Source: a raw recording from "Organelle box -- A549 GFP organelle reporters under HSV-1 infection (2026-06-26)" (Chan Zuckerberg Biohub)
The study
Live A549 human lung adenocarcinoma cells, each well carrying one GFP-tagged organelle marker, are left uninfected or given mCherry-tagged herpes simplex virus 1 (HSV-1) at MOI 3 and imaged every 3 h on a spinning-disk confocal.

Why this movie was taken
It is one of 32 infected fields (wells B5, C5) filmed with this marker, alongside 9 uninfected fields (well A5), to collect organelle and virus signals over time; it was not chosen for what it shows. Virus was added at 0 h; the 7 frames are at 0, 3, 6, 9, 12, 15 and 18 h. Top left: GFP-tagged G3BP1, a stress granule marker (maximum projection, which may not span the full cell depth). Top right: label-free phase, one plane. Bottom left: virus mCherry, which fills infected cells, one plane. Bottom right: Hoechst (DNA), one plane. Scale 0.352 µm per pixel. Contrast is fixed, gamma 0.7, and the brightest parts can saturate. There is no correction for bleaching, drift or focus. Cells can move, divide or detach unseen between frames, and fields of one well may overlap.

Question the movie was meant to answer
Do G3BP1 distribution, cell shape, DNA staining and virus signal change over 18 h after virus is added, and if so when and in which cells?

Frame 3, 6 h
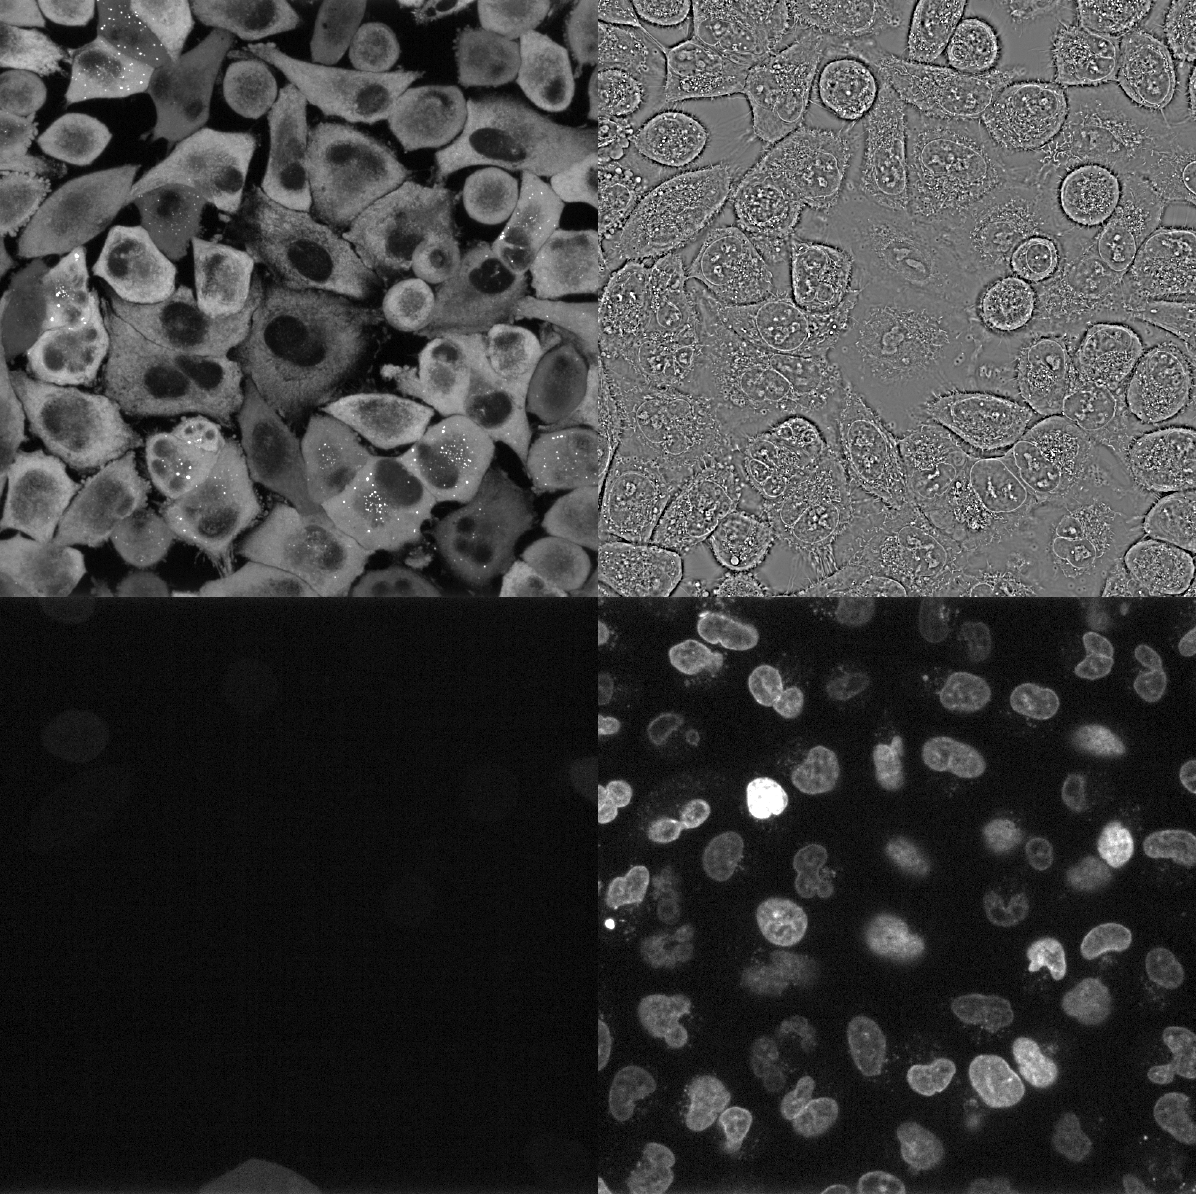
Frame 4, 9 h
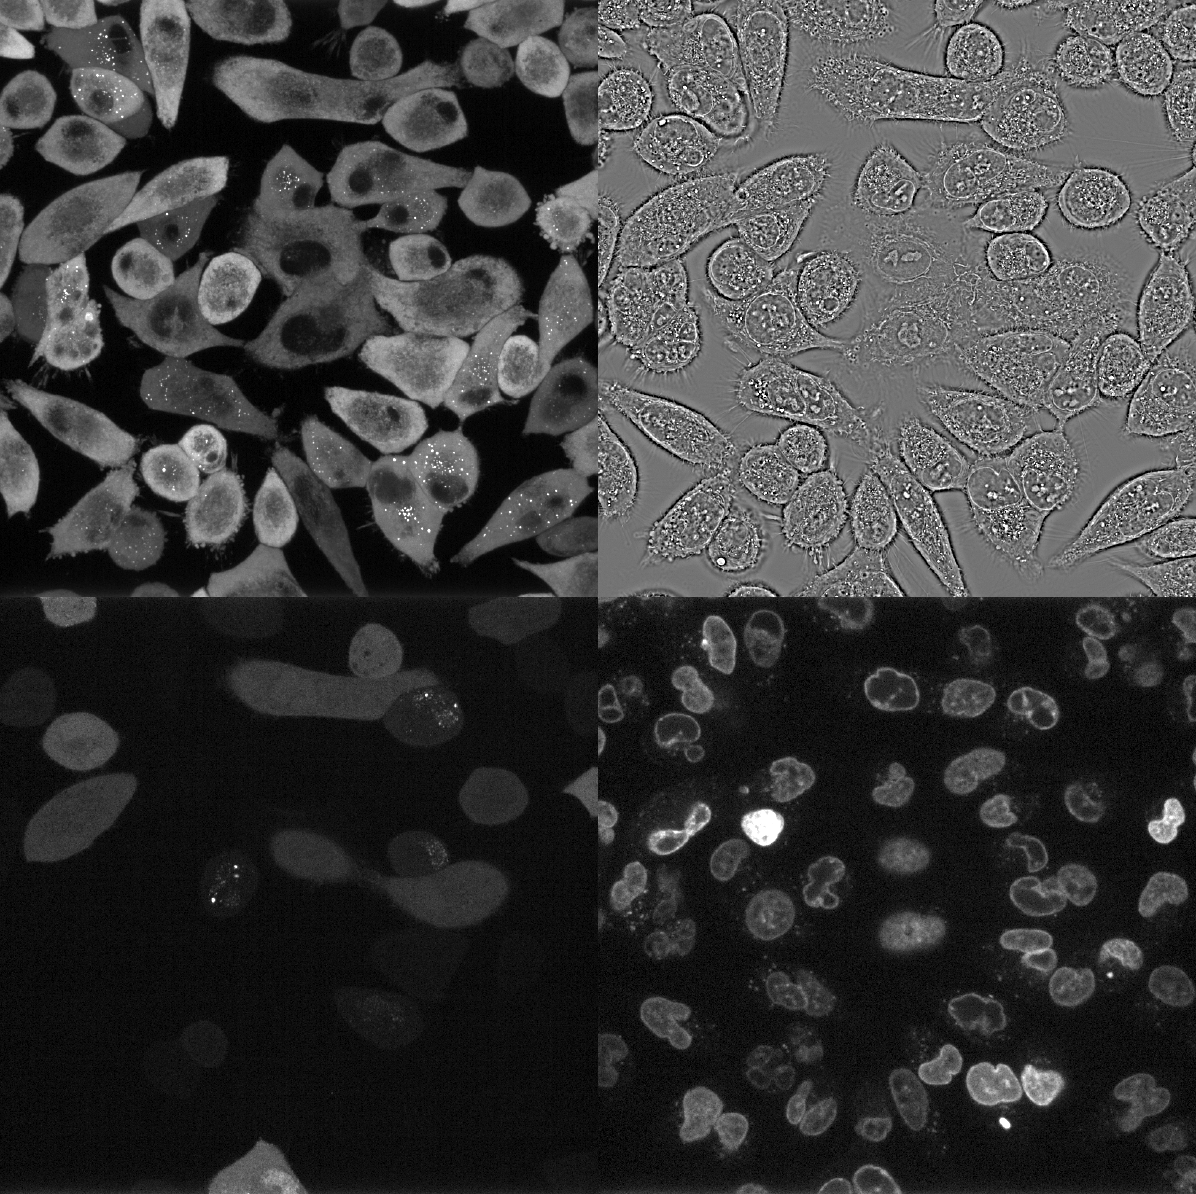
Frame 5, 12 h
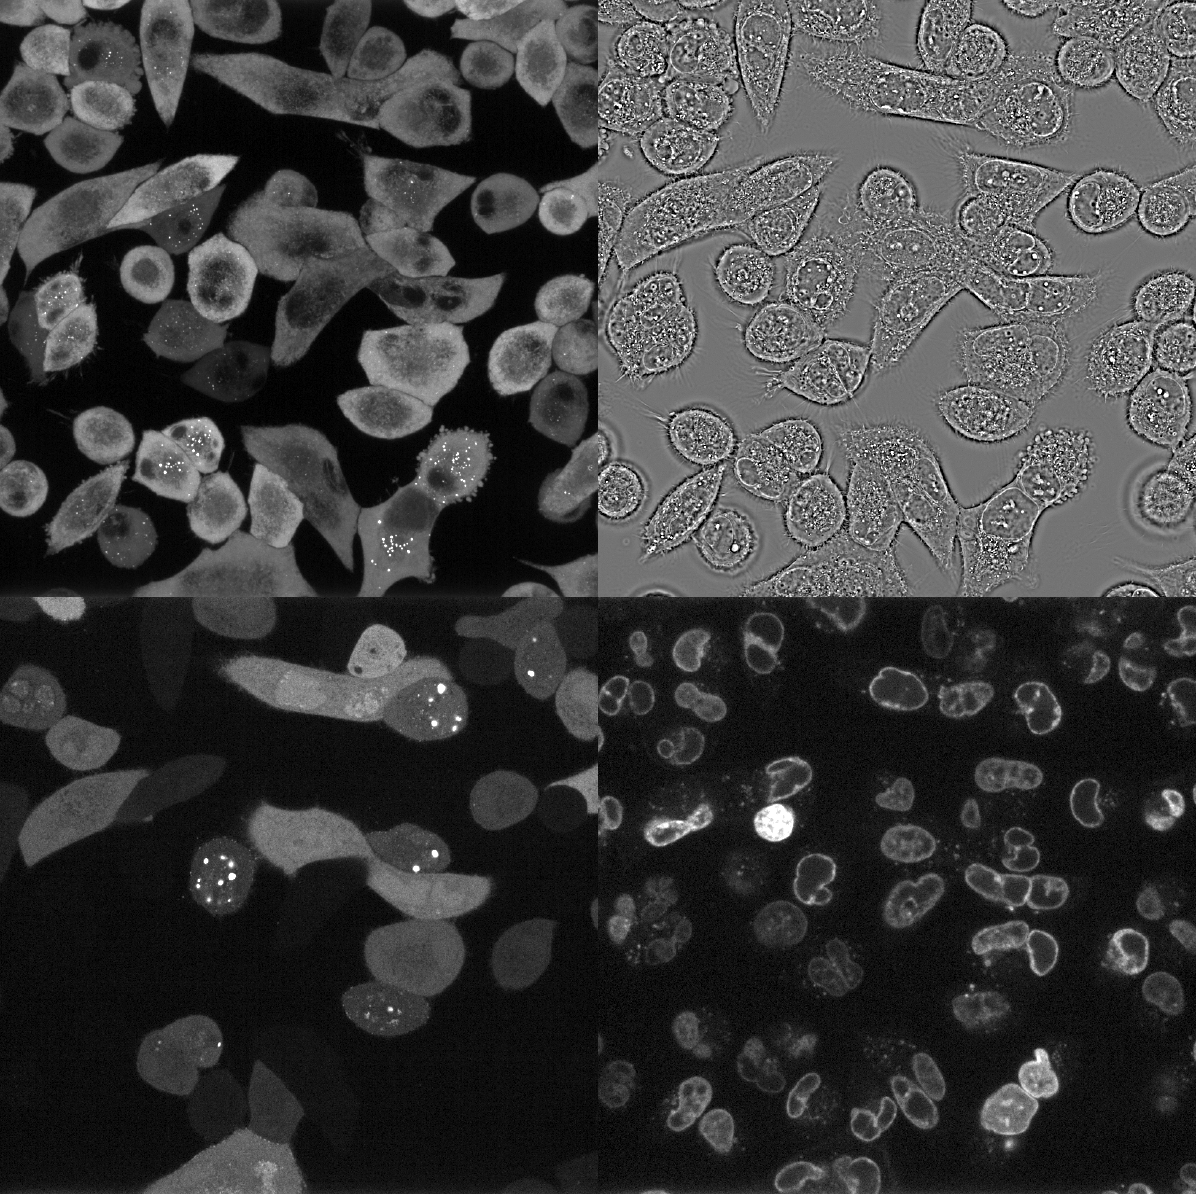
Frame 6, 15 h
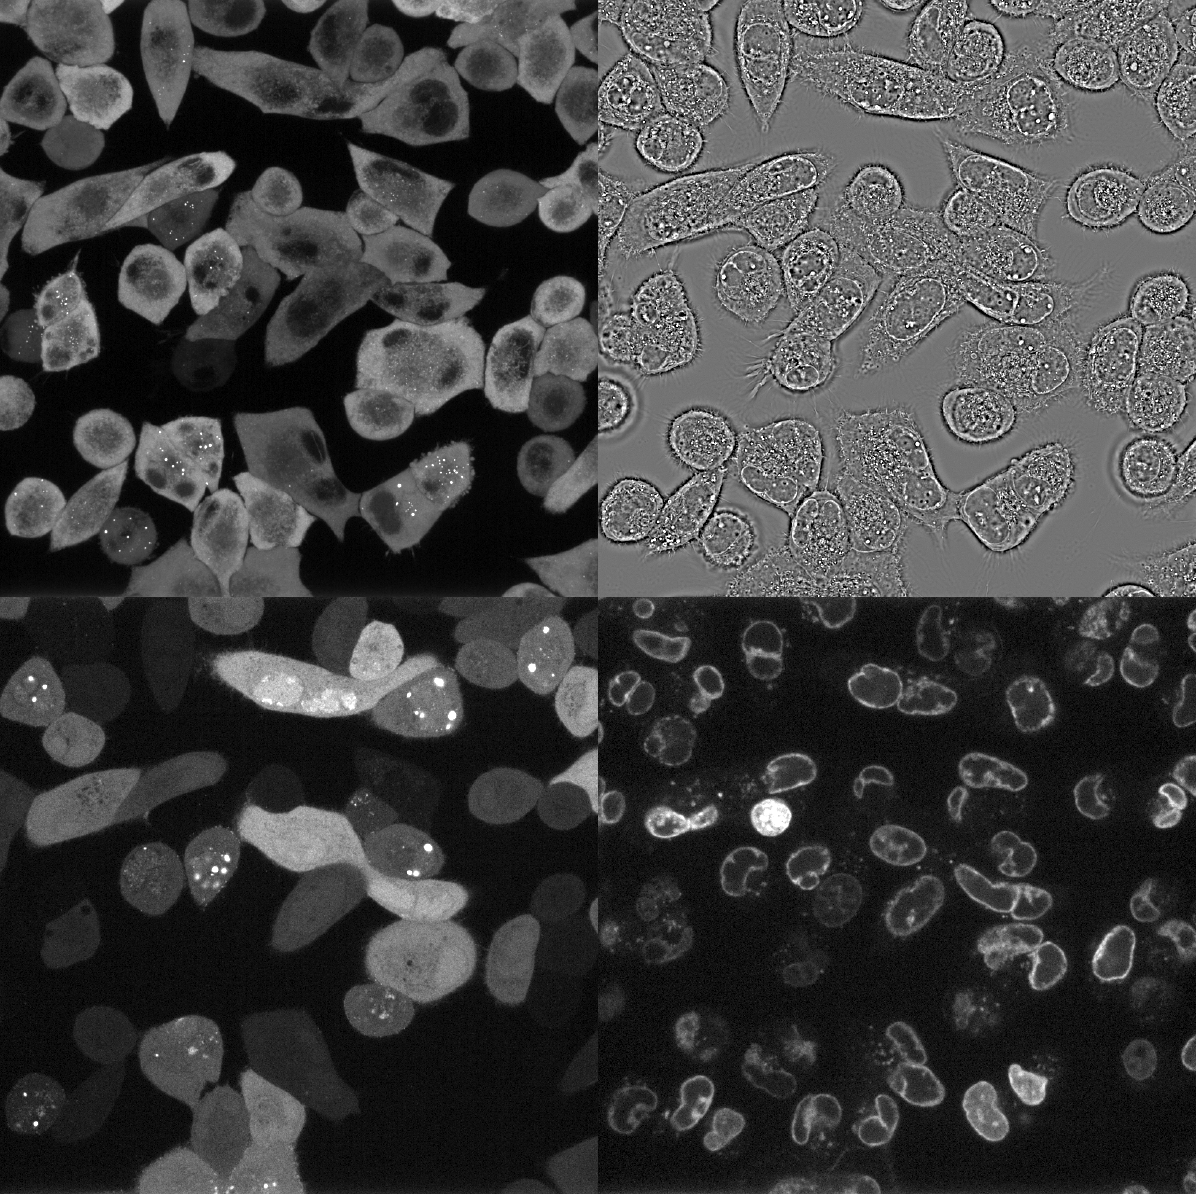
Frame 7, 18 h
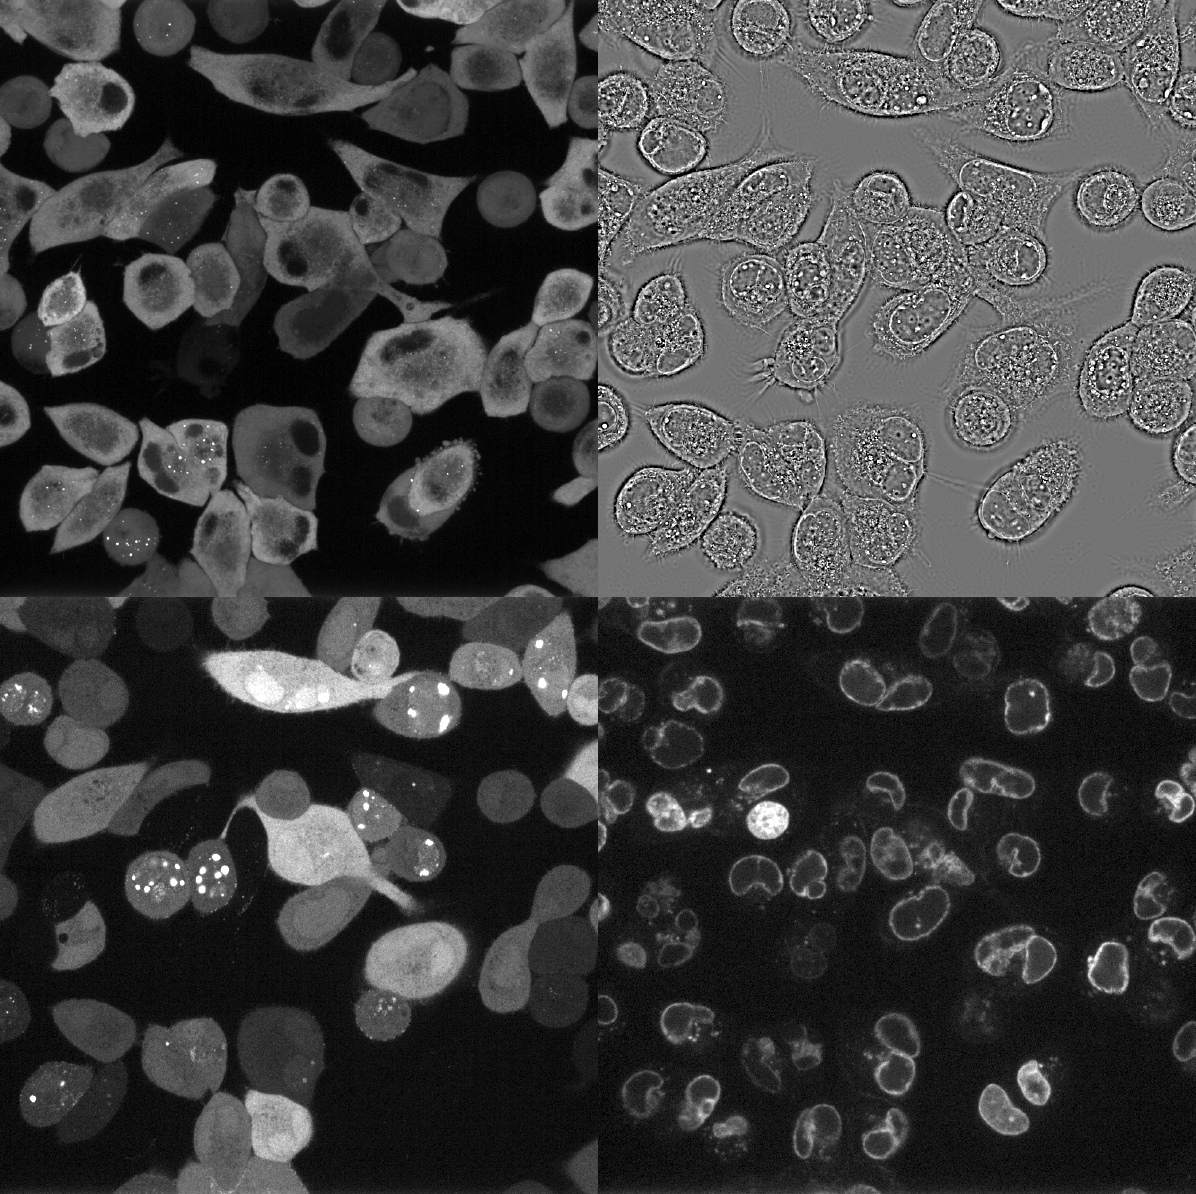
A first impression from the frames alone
Virus mCherry takes two forms: diffuse in the brightest cells, discrete nuclear bodies in dimmer ones. Seen: the brightest cells (long top cell, central cell) are mainly diffuse, though the top cell's mCherry also concentrates over its nuclei. Several dimmer cells carry compact mCherry bodies within their nuclear outlines. These start as fine puncta and become fewer and larger over about 3 h in more than one cell. The background describes mCherry as filling infected cells, so a free reporter does not predict bodies. Known: fluorescent VP26 fusions can aggregate in nuclei (PMC3432071). Inference: the forms could be infection stages, recombinant viruses in a mixed stock, or a reporter captured by nuclear assemblies. Total expression level alone does not explain them, because the brightest cells are not the most punctate.

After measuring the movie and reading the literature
Virus reporter clumps in some infected nuclei
In 49 of 166 infected cell nuclei scored at 18 h the herpes virus's red reporter had gathered into bright bodies, while in the others it looked even in the plane imaged; this resembles known clumping of red-tagged viral capsid protein, but the archive does not say what the reporter is attached to.

What cannot be tested comes first: the record names no construct, and there is no capsid stain, clonal virus or z-stack, so the cause and identity of these bodies are inferred.

What is seen: at 18 h, 49 of 166 scored mCherry-positive nuclei in four infected fields from two wells contained strong mCherry bodies, while neighbours were smooth in the plane imaged. They lie within Hoechst outlines, have no GFP counterpart, recur in all three other infected movies, and are absent from 14 frames of two uninfected movies.

Two parts of the first reading shrink. Bodies are not shown to belong to dimmer cells: level is the same with and without them (p=0.33 at 18 h). The brightest nuclei had few bodies (2/18), but only 6 of 16 implanted spots were found in such nuclei. Before saturation, future brightest cells had bodies in 2/15 and others in 26/107 (p=0.52), the first reader's direction but undecided. And 'fewer and larger' holds in only 6 of 18 followed nuclei, although body area grew in 15 of 18. Body scores are graded, so 'two forms' is too sharp.

State lasts over 3 h steps: among close links from 12 to 18 h, 33 of 36 body nuclei kept bodies, against 13 expected by chance, and 73 of 83 others stayed without. Of 67 nuclei first matched by 12 h, 43 never showed bodies. So a compulsory punctate stage before diffuse is unlikely, but later conversion from diffuse is open.

Could processing make this? The mCherry panel is a single plane, not a projection or average, so projection cannot place bodies in nuclei. Reduction, gamma and 8-bit clipping can hide faint bodies and distort sizes, but at 9-12 h most bodies have no saturated pixel (for example 77 of 93 in main at 12 h), and controls under the same display have none. One plane can miss bodies: fractions rise slightly with Hoechst sharpness (15/66, 23/65, 25/66).

The best explanation is a capsid-protein fusion, probably VP26, aggregating in nuclei. PMC3432071, the nearest paper opened, reports such aggregates, fewest with mRFP and varying with cell type and time; PMC4664988 reports them with mCherry in pseudorabies virus. Against it: the record's 'fills infected cells', a nucleus/cytoplasm ratio near 1.17 in both groups, and cytoplasmic puncta not significantly enriched. A mixed stock has a pseudorabies precedent but is untested. What is left as new is a modest live-cell history in A549; mostly this warns that the mCherry is not simply a cell fill.

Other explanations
Probabilities overlap; cause of the bodies and cause of cell-to-cell variation are separate. (1) Mixed stock or coinfection as cause of variation, about 20%. For: state persists (33 of 36), one C_5_13 cell has bodies with almost no haze, and pseudorabies viruses show both phenotypes by genotype. Against: graded scores, 26 gains and 12 losses in all links. Untested. (2) Infection stage as main cause of variation, about 25%. For: more links gain (26) than lose (12) bodies. Against: of 67 nuclei first matched by 12 h, 15 had bodies at once, 9 gained them, 43 never showed them; Hoechst margination no different (p=0.23-0.76). Conversion after 18 h not excluded. (3) Free mCherry captured by viral or host nuclear assemblies, about 12%, not excludable without the construct. (4) Cytoplasmic vesicles over the nucleus, under 5% for large bodies; no z-stack. (5) Artefact of display or bleed-through as the source of bodies, under 2%; focus as a source of false body-free calls, likely for a minority: body fraction is 15/66, 23/65, 25/66 by rising Hoechst sharpness.

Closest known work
NEAREST: PMC3432071 (passages read). HSV-1 with GFP-, YFP-, CFP- or mRFP-VP26; nuclear aggregates containing VP5 and VP26, fewest with mRFP, depending on tag, cell type and time, often without capsids. Same: late nuclear bodies of a red reporter in HSV-1. Differs: Vero, HeLa, RPE and neurons; known construct. PMC4664988 (passages read): review with new pseudorabies mCherry-VP26 data; aggregates called dead-end assemblons; the Figure 5D-K caption suggests comparable nuclei. Differs: fixed PtK2 cells at 6 h. PMC3116869 (passages read): in pseudorabies, VP26-mRFP is nuclear and punctate while another recombinant's dTomato fills cells; deliberate coinfection of neurons. PMC5977239 (passages read): notes earlier HSV-1 VP26 fusions that aggregated or reverted to non-fluorescent; its HSV-2 virus did not aggregate. PMC2913958 (passages read): VP26-mutant HSV-1 capsid aggregation. PMC6570482 and PMC12153267 (not opened): HSV-1 cell-to-cell variability. LEFT AS NEW: live A549 per-nucleus histories showing short-term persistence and no dependence on reporter level below saturation; not seen in the passages read, but a small addition.

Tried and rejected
Could not be run: construct identity, VP5/ICP8/PML staining, clonal stock, z-stacks, faster imaging. Not run: bimodality, binucleate concordance, clonality. First detector marked cell edges and crashed; a looser version gave more body-positive nuclei in BRIGHTER cells, against the first reader, e.g. 2/17, 11/17, 14/17 by tercile in B_5_2, but its absolute floor disfavours dim cells and it counts texture, so a brightness-scaled threshold was used. That threshold loses spots in saturated nuclei (6/16). Hoechst margination, mean Hoechst (p=0.39, 0.070, 0.064), G3BP1 and nuclear area did not separate the groups. Focus: pooled Hoechst sharpness 0.512 vs 0.485, p=0.078, no field significant; terciles 15/66, 23/65, 25/66, so some body-free calls may be focus misses. Early links are poor where the stage moved (10 of 60 in B_5_2 at 9 h). Pooled p-values treat nuclei and repeated links as independent and are optimistic.

